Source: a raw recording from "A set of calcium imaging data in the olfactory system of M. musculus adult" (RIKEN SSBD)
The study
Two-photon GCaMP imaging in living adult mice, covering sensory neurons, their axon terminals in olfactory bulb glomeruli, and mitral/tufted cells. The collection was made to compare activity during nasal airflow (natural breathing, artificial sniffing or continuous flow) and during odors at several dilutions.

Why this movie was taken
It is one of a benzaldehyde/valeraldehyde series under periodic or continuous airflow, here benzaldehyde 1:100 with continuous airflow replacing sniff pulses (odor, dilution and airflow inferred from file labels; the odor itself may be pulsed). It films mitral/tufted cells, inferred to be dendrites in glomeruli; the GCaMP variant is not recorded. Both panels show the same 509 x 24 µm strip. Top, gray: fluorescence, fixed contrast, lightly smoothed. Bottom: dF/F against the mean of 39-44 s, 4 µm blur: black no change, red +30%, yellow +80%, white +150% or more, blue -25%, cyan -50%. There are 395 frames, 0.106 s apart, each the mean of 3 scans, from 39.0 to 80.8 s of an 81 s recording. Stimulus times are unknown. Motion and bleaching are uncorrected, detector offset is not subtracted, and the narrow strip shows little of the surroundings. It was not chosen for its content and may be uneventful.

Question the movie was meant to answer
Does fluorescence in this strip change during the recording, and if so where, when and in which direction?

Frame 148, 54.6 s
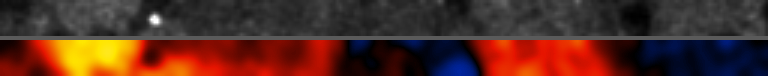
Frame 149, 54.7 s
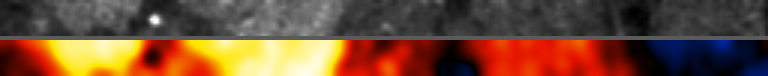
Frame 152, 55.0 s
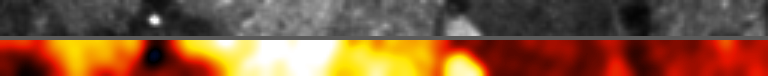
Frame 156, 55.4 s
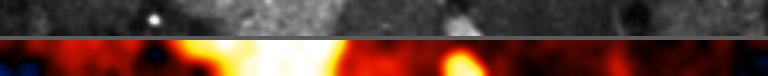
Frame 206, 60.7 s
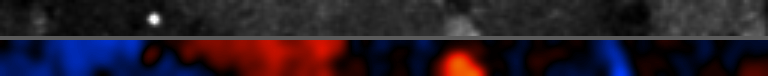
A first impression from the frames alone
The first unit to fire is then suppressed for over 20 s and slowly recovers. Seen: this patch leads the response (about 70-75% at 54.6 s, about 100% at 54.7 s), crosses baseline near 56 s, sits about 10-15% low within nearly fixed borders while later volleys drive the large unit, and returns to baseline by 80 s. The notes report that valeraldehyde drives it at every pulse. Recovery argues against bleaching, and the steady bright spot against a large focus shift. Inference: an initial sensory volley is followed by odor-specific interglomerular inhibition, receptor block or desensitization, or lost tonic input. Suppression that outlasts the train by about 20 s is long for fast GABA-A inhibition alone, so a slow process (GABA-B, modulatory or peripheral) deserves testing.

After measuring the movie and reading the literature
Benzaldehyde silences one glomerulus after one burst
In three of three benzaldehyde movies of one field in a mouse's smell center, a patch fires at the first puff and then stays dark for about 17 seconds or more; in the one of these with rhythmic air puffs, it and a second area stop following the puffs, while another odor drives the patch at every pulse.

The tests that would settle the cause, imaging sensory terminals of this glomerulus, varying dilution and measuring odor at the nose, could not be run. What follows is seen unless marked otherwise.

In 3 of 3 benzaldehyde movies a glomerulus-sized patch of mitral/tufted dendrites answers with one burst and then goes dark; in 0 of 3 valeraldehyde movies does it do so during the train. All appear to be one field, so probably one animal. In movie 72 it falls below baseline by 56 s and stays about 15% low in the dF/F panel, or about half with display black removed; true depth is unknown. The dark hole and right unit are unchanged, texture correlation stays at 0.94 or above and borders match the first response. Scan averaging or excerpting cannot create this plateau, though the late start hides earlier events.

Two parts of the first reading fail. The patch is tied for first with another unit. It does not recover gradually: it is flat until about 73 s, when airflow apparently ends, then returns in 72, partly in 73 and not in 75. Texture also changes then, so recovery is the weakest part.

One measurement extends the finding. Before benzaldehyde in movie 75, the patch follows each artificial sniff with 19% amplitude; at 61-72.5 s this is 0.1%, below the shuffle limit of 0.7%, although small tissue jitter continues. The right unit and large-unit core keep about 10%. A second region, x 350-430, also falls to about noise, so the loss is not unique to the patch. After valeraldehyde the patch keeps about half (all). This is one movie.

The simplest cause, inferred, is failure of sensory input: strongly driven neurons fire once and enter depolarization block or deep adaptation. PMC11633753 describes a fall below baseline and rebound in mitral/tufted glomeruli, with matching adaptation in sensory terminals that survives GABA-B and D2 block. The large sniff-locked return of unit 500-590 in movie 75 (103% against 8-9%) would fit odorant washing out. Against this, signs of lingering odor are weak in the periodic pair (+34 against +26% in the large unit), and movie 75 never recovers. Inhibition from unseen glomeruli remains possible; drive of the large unit alone is not sufficient, since valeraldehyde drives it harder without silencing the patch.

So the silencing is a new case of a known kind. What is left as new is loss of airflow following and the exaggerated return of a second unit, each in one movie. The source's Figure 8 could not be seen and may plot them.

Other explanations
(a) Inhibition from other glomeruli, about 25%. For: two regions go quiet while the large unit and triangle stay active after benzaldehyde. Against: valeraldehyde drives the large unit harder (about +690% vs +370-470%) yet the patch answers every pulse, so that unit's drive is not sufficient. Unseen benzaldehyde glomeruli remain possible.
(b) Receptor block or inverse agonism after a first excitation, about 10%. Against: the same odor first excites the patch strongly.
(c) Transmitter depletion or intraglomerular GABA-B inhibition, about 8%. Against: valeraldehyde gives first peaks as large (+327 and +343% in 79 and 77) without it.
(d) Focus, motion, bleaching or processing, about 2%. Against: controls in observation_details. For: bright-spot flux falls up to 27% in 75.
Processing: averaging three scans (0.106 s) limits latency order but cannot create a 17 s plateau; the 0.6 s cycle is sampled about 5.7 times. Undisclosed offset makes depth uncertain, not its sign. The 39 s start hides earlier stimuli, so baseline may not be rest. A 24 um strip hides neighbours; scattered light can mix signals: the residual patch ripple in the train follows the large unit (r = 0.66, 0.73, 0.17; slope 0.01-0.03), and the dark hole itself shows sniff modulation.
Recovery: airflow end, elapsed time and possible focus change are confounded. After valeraldehyde the patch rises about +30-40% when airflow ends, so reaching zero at 80 s need not mean full recovery.

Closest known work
PMC11633753 (opened): nearest. Same: strong odor gives a brief response that falls below baseline, with delayed rebound, in mitral/tufted glomeruli, and rapid adaptation in sensory terminals; explained by depolarization block. Differs: ethyl tiglate and hexyl acetate; in the passages read, keyword search for airflow and mechanosensation returned no test of airflow-locked glomerular responses.
PMC13116878 (opened by keyword): basal glomerular calcium depends on sensory spiking and airflow; cites airflow responses in about 50% of glomeruli for sensory axons and 80% for mitral dendrites. Fits a floor when input is lost; no odor-induced loss of airflow following in the passages read.
PMC8474650 (opened by keyword): mitral/tufted adaptation exceeds that of sensory input; leaves recovery time and odor specificity open.
PMC7335155 (opened by keyword): receptor antagonism in mixtures, not silencing by one odor.
PMC6367436 (abstract only): strong lateral inhibition comes from few glomeruli.

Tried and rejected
'First unit to fire': rejected (tie). 'Slow recovery throughout': rejected (flat to about 73 s). Bleaching, gain, repeated frames: rejected. Large unit as sufficient inhibitor: rejected. Loss of motion as cause of lost sniff modulation: rejected, vertical jitter persists though horizontal jitter falls from 0.117 to 0.031 px. Dimming as cause: rejected, 0.3% of current brightness. Uniqueness of the patch in losing airflow following: my earlier implication, withdrawn (x 350-430 also loses it). Airflow end as sole trigger of recovery: not established, fails in 75. Sniff-rate measure validated where modulation is visible (right unit 14.7%, valeraldehyde patch 109% in train).

